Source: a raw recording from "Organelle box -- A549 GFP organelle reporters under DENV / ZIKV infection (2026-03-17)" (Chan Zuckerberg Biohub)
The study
Live A549 human lung adenocarcinoma cells, each well carrying one GFP-tagged organelle marker, were imaged in 3D on a spinning-disk confocal in two uninfected wells, one Dengue-infected well and one Zika-infected well.

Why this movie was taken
It is one of 18 uninfected control fields for NPM1 (wells A1 and B1; this one is B1), for comparison with infected fields. It was not chosen for any event. Left panel: GFP-tagged NPM1, a nucleolus marker, as a maximum projection that may not span the whole cell depth, shown with gamma 0.7; the brightest parts can saturate. Right panel: label-free phase of the same field, one plane, reconstructed from brightfield. Scale 0.353 µm per pixel. Five frames, at 0, 6, 12, 18 and 24 h after the first; filming began a few hours after virus was added to the infected wells. Cells can move, divide or detach unseen between frames. Contrast is fixed; bleaching, drift and focus are uncorrected. Fields of one well may overlap and are not independent replicates.

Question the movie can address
Without virus, what happens over 24 h to the NPM1 signal, and to the number, shape and position of the cells?

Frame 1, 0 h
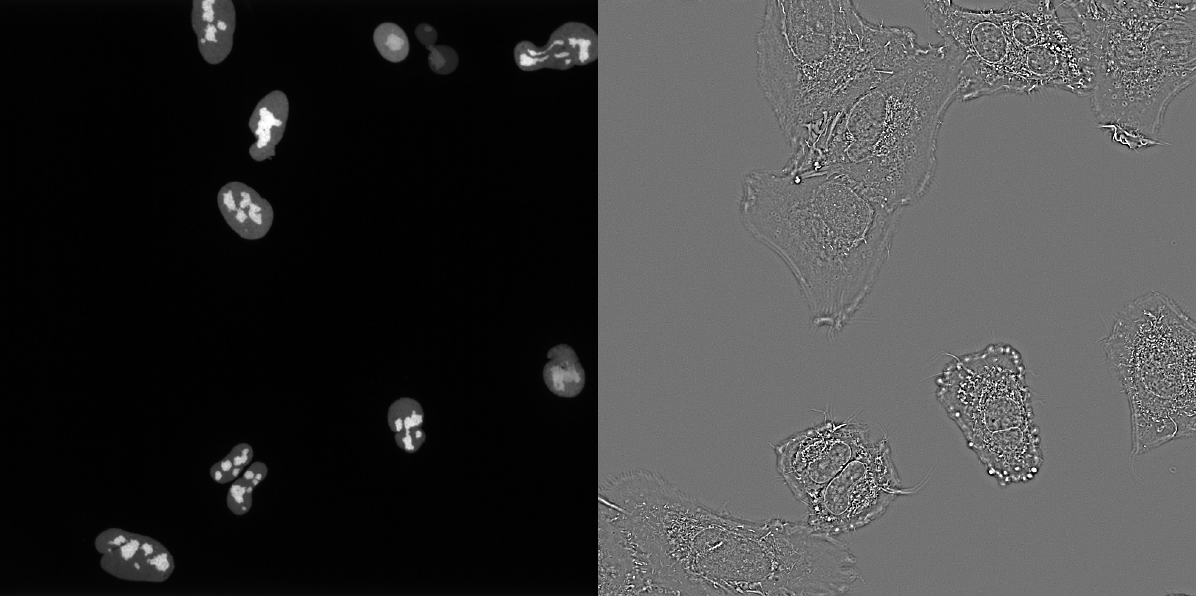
These A549 cells are adherent lung adenocarcinoma cells in interphase, and their GFP-NPM1 reports the nucleolus, where ribosomes are made. NPM1 concentrates in the granular component, the outer phase in which pre-ribosomal particles mature. It binds rRNA and arginine-rich proteins there through weak multivalent contacts (PMC4786410), while exchanging with a dilute nucleoplasmic pool. In other work, blocking rRNA synthesis rounds nucleoli and releases NPM1 into the nucleoplasm, and mitosis disperses it. This uninfected field sets the baseline of growth, division and migration against which Dengue or Zika effects can be judged.

At the start, most nuclei hold several irregular, lobed nucleoli over a fainter nucleoplasm, a form consistent with active ribosome production. One nucleus carries a single large branched nucleolus, probably fused from several. About a dozen nuclei or nuclear lobes are present, and none shows the dispersed NPM1 of a mitotic cell. Nuclear shape varies: some are notched, and one is drawn out with a narrow waist. Near the upper edge, three small nuclei lie in what appears to be one cell body, probably a multinucleate cell. One of them holds about four times as much nucleoplasmic NPM1 as the other two; if they share a cytoplasm, unequal import or retention by each nucleus is a likelier cause than expression. Two small, abutting cells with paired nuclei are probably recent daughters. The cells are sparse, with thin spread margins and open substrate to move into.

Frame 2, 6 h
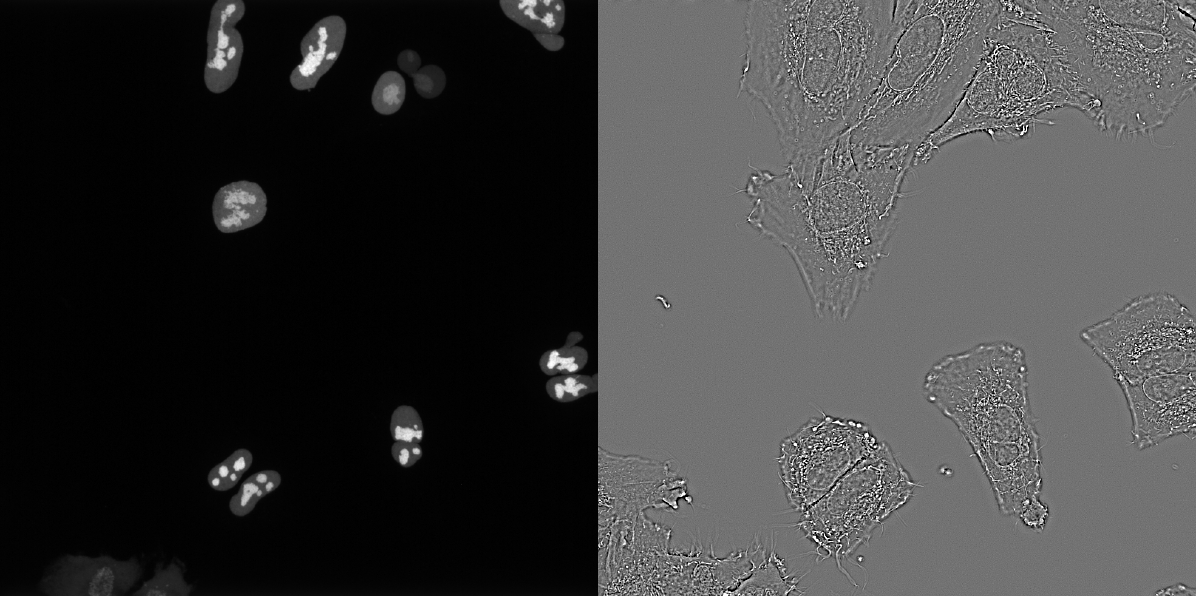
The cells keep growing and moving, and two divisions have probably occurred. At the lower edge, the bright nucleus is gone and two adjoining cells have NPM1 throughout the cytoplasm, each with a small nucleus speckled with fine NPM1 foci. This is the look of cells leaving mitosis: NPM1 is being reimported and gathered into small bodies before full nucleoli form. They are probably that nucleus's daughters, although other cells may have entered.

Beside the right edge, the single nucleus with faint nucleoli has given way to two abutting nuclei with bright, lobed nucleoli and a small extra body. Mitosis disperses NPM1 and daughters rebuild nucleoli as rRNA synthesis resumes, so the earlier faintness may have been a late pre-mitotic state. The division itself fell between frames, and incomplete cytokinesis remains possible.

The central nucleus is now rounder, its nucleoli dimmer, frayed and granular. This may be early disassembly before mitosis; in other cells, nucleolar proteins including NPM1 are among the first to leave chromatin in prophase (PMC8823707). Reduced rRNA synthesis is an alternative.

The branched-nucleolus cell has migrated about 30 µm up the group. The three small nuclei moved together in the opposite direction, by roughly 10 to 18 µm, supporting one multinucleate cell, and their NPM1 levels stay unequal. The isolated cell has narrowed toward a tail, suggesting polarization.

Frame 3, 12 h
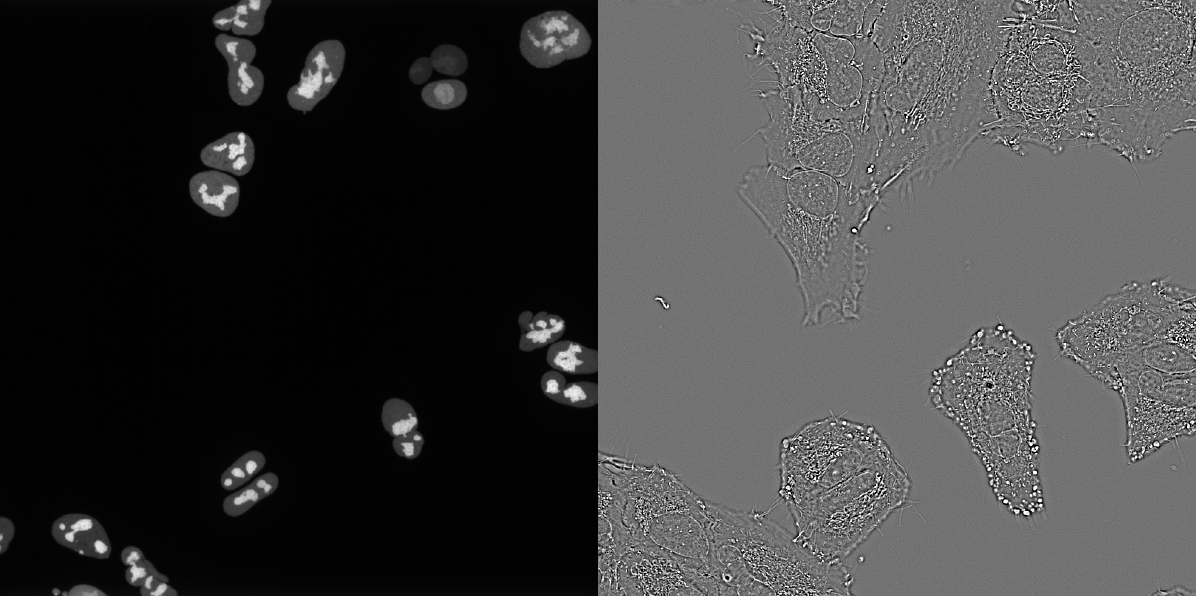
The central cell has probably completed mitosis: its single nucleus with frayed nucleoli has given way to two abutting nuclei with bright, compact, lobed nucleoli. This supports reading that earlier state as pre-mitotic rather than as lasting transcriptional stress. The daughters have evidently regathered NPM1, as expected once rRNA synthesis resumes. Near the upper right corner, a large rounded nucleus now has similarly dim, fragmented nucleoli, so it may divide next.

At the lower left, the diffuse cytoplasmic NPM1 is gone and several nuclei with bright nucleoli occupy the area. Reimport after mitosis would explain this, but cells have also probably entered, as may the third nucleus at the right edge.

The multinucleate cell's trio stays together while its brightest nucleus turns. That nucleus keeps one weakly contrasted, rounded nucleolus, and still holds more than twice as much nucleoplasmic NPM1 as its two dim neighbours. Nuclei that apparently share a cytoplasm have thus held unequal NPM1 for 12 h, which points to differences in import or retention between them, with weak nucleolar binding of NPM1 or reduced ribosome production as a further possibility. In other work, multinucleate cells also load nuclear proteins unevenly (PMC8035210). The isolated cell has lost its tail-end knob and its margin is beaded, suggesting edge remodelling with little net migration.

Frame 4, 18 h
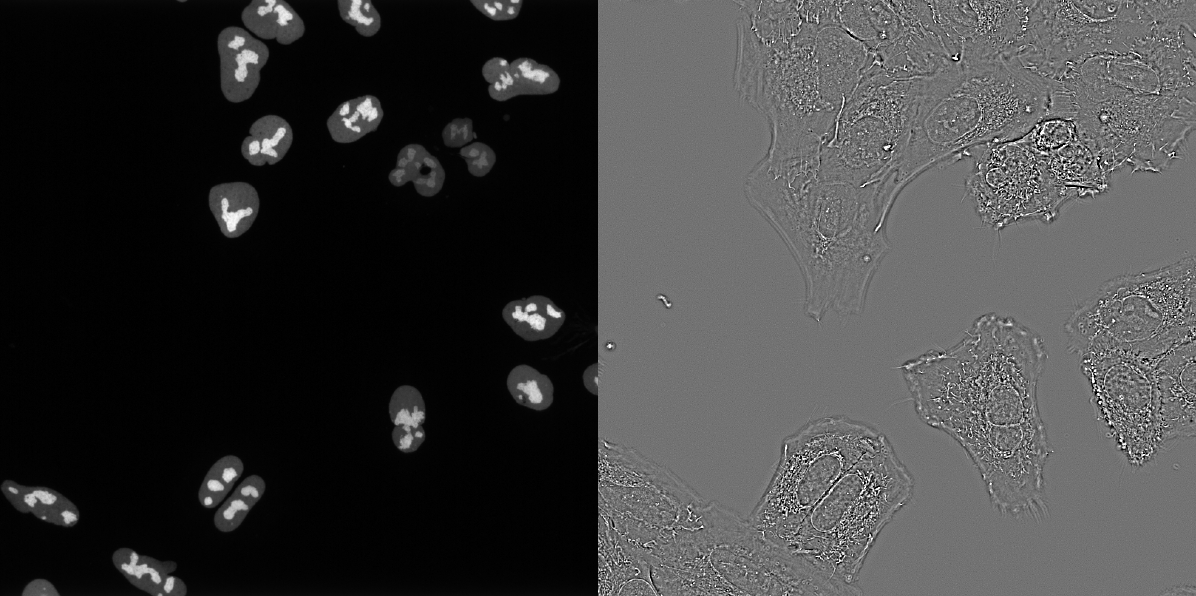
The multinucleate cell has probably been through an abnormal mitosis, and its NPM1 has been shared out afresh. All three nuclei now carry similar nucleoplasmic NPM1, where one had held more than twice as much as the others, while their summed signal stays in the earlier range. Mixing of nuclear contents after envelope breakdown would do this. The single rounded nucleolus is replaced by several small, irregular ones in all three nuclei, and the largest nucleus is now lobed around a hole. Envelopes reforming around scattered or ring-arranged chromosomes can give such shapes, and new nucleoli form at separate rDNA sites. The compact, dense cell body, part of it rounded around one small nucleus, suits incomplete respreading or abnormal cytokinesis, though envelope rupture under stress remains possible. This weakens my earlier reading against imminent mitosis.

The large upper-right nucleus with fragmented nucleoli is gone, and bright lobed nuclei lie nearby, consistent with the predicted division but not proof of it. At the right edge, faint NPM1-filled fibres fan inward from a source just beyond the field. They resemble the retraction fibres of a rounded mitotic cell whose NPM1 is dispersed.

The central daughters' nuclei have moved apart, from about 15 to 26 µm, and keep bright branched nucleoli, suggesting sustained ribosome production as the cells spread. The isolated cell has broadened, with a smoother margin and fine fibres at its tail, probably extending a lamella while retracting behind. The paired nuclei stay together.

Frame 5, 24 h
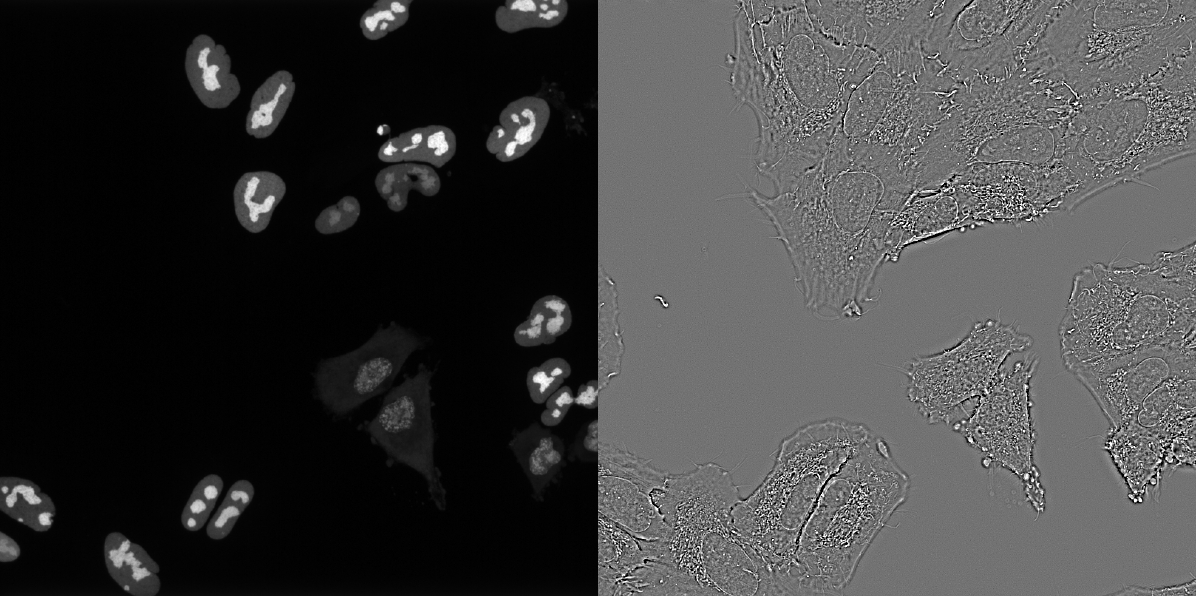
The isolated cell has divided, and its daughters are caught rebuilding their nucleoli. Its single narrow-waisted nucleus has given way to two separate cells, whose small oval nuclei hold many fine NPM1 foci while dilute NPM1 still fills the cytoplasm. In other work, mitotic exit leaves nucleolar proteins in prenucleolar bodies that first assemble at the chromosome periphery (PMC4032110) and feed into nucleoli as rRNA synthesis resumes and NPM1 is reimported. The blebbed, tapering margins suit incomplete respreading.

At the right edge, two more neighbouring cells have cytoplasmic NPM1 and speckled nuclei, one with a lobed nucleus and partly merged foci. They are probably another pair of sisters, perhaps slightly further into the same recovery. Just above them, two nuclei or nuclear lobes are joined by a narrow NPM1-bright bridge, perhaps left by incomplete chromosome segregation or simply a deeply pinched nucleus.

The multinucleate cell's material has stretched along the group's edge. Its holed nucleus is now horseshoe-shaped, and a bilobed nucleus may combine the two smaller ones. Their NPM1 remains evenly shared, and their summed signal is close to what the isolated cell's nucleus held before dividing. Their dimness therefore reflects weak concentration in nucleoli more than low expression. A small NPM1-bright body beside a neighbouring nucleus is probably a micronucleus or bud.

About 22 nuclei are now visible, against roughly a dozen initially, reflecting division plus cells entering.

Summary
These uninfected A549 cells cycled, spread and moved while their nucleoli came apart around mitosis and reformed after it. NPM1 condenses in the granular component, where ribosomal subunits mature, so bright lobed nucleoli suggest active ribosome production in interphase. At 0 h about a dozen nuclei were present, mostly with such nucleoli. By 6 h the single faint right-edge nucleus had given way to two bright ones, and two lower-edge cells showed cytoplasmic NPM1 and finely speckled nuclei, gone by 12 h. The central nucleus, frayed at 6 h, was replaced by two bright nuclei at 12 h, which had separated by 18 h. By 24 h the isolated cell had become two cells with many fine NPM1 foci and cytoplasmic NPM1, the clearest picture of nucleolar rebuilding after mitosis; a second such pair lay at the right edge. The multinucleate cell reorganized its nuclei and evened out their unequal NPM1 between 12 and 18 h, probably through abnormal mitosis. Several cells kept bright nucleoli throughout. The divisions themselves fell between frames.

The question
The movie answers it partly. Without virus, NPM1 stays nucleolar in most cells at every time point; dimming, fragmentation and cytoplasmic signal affect individual cells and are mostly consistent with mitosis (6, 12, 18 and 24 h). The multinucleate cell is an exception, with weakly contrasted nucleoli throughout. The paired nuclei keep a nearly constant nucleoplasmic level, so bleaching is not a major cause. Nuclei rise from about 12 to about 22, through probable divisions (by 6, 12 and 24 h, and perhaps 18 h) and entry across the edges; six-hour gaps prevent separating these contributions or excluding losses. Cells stay attached and mostly well spread, with temporary compact, blebbed or tapered forms, and cover about 38% of the field at first and 56% at the end. The upper group migrates and fills in, while the isolated cell and the pair barely travel. One field cannot give typical rates, and without infected fields it shows no viral effect.

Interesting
1. Frayed, dim nucleoli may mark a pre-mitotic state. The central nucleus had them one frame before two nuclei appeared, the isolated cell's upper nucleolus looked granular at 18 h, and in a control field from the other uninfected well a large frayed nucleus was likewise followed by two abutting nuclei. NPM1 is known to leave chromatin very early in prophase (PMC8823707), but catching the state at six-hour sampling hints that it lasts longer than brief prophase disassembly. Confidence is moderate; test with five-minute imaging and a FUCCI cell-cycle reporter.

2. Three nuclei apparently sharing one cytoplasm held unequal NPM1 for 12 h, then similar levels once their shapes and nucleoli had been remade at 18 h, with little change in total. Envelope breakdown may pool and redistribute a protein that each nucleus had imported or retained differently. Uneven nuclear protein loading is known in multinucleate cells, though such cells often stop proliferating (PMC8035210). Confidence is moderate; test with live DNA, a membrane label and an import reporter.

3. The paired cells stayed together for 24 h and roughly doubled their spread area, from about 1,100 to 2,300 µm², without dividing, while one nucleus's nucleoli became rounder. Their nuclei grew, so they may simply be progressing slowly, or they may have left the cycle with reduced rRNA synthesis. Confidence is low, since 24 h may be under one cycle; test with longer tracking, EdU and 5-ethynyl uridine labelling, and p21 staining.

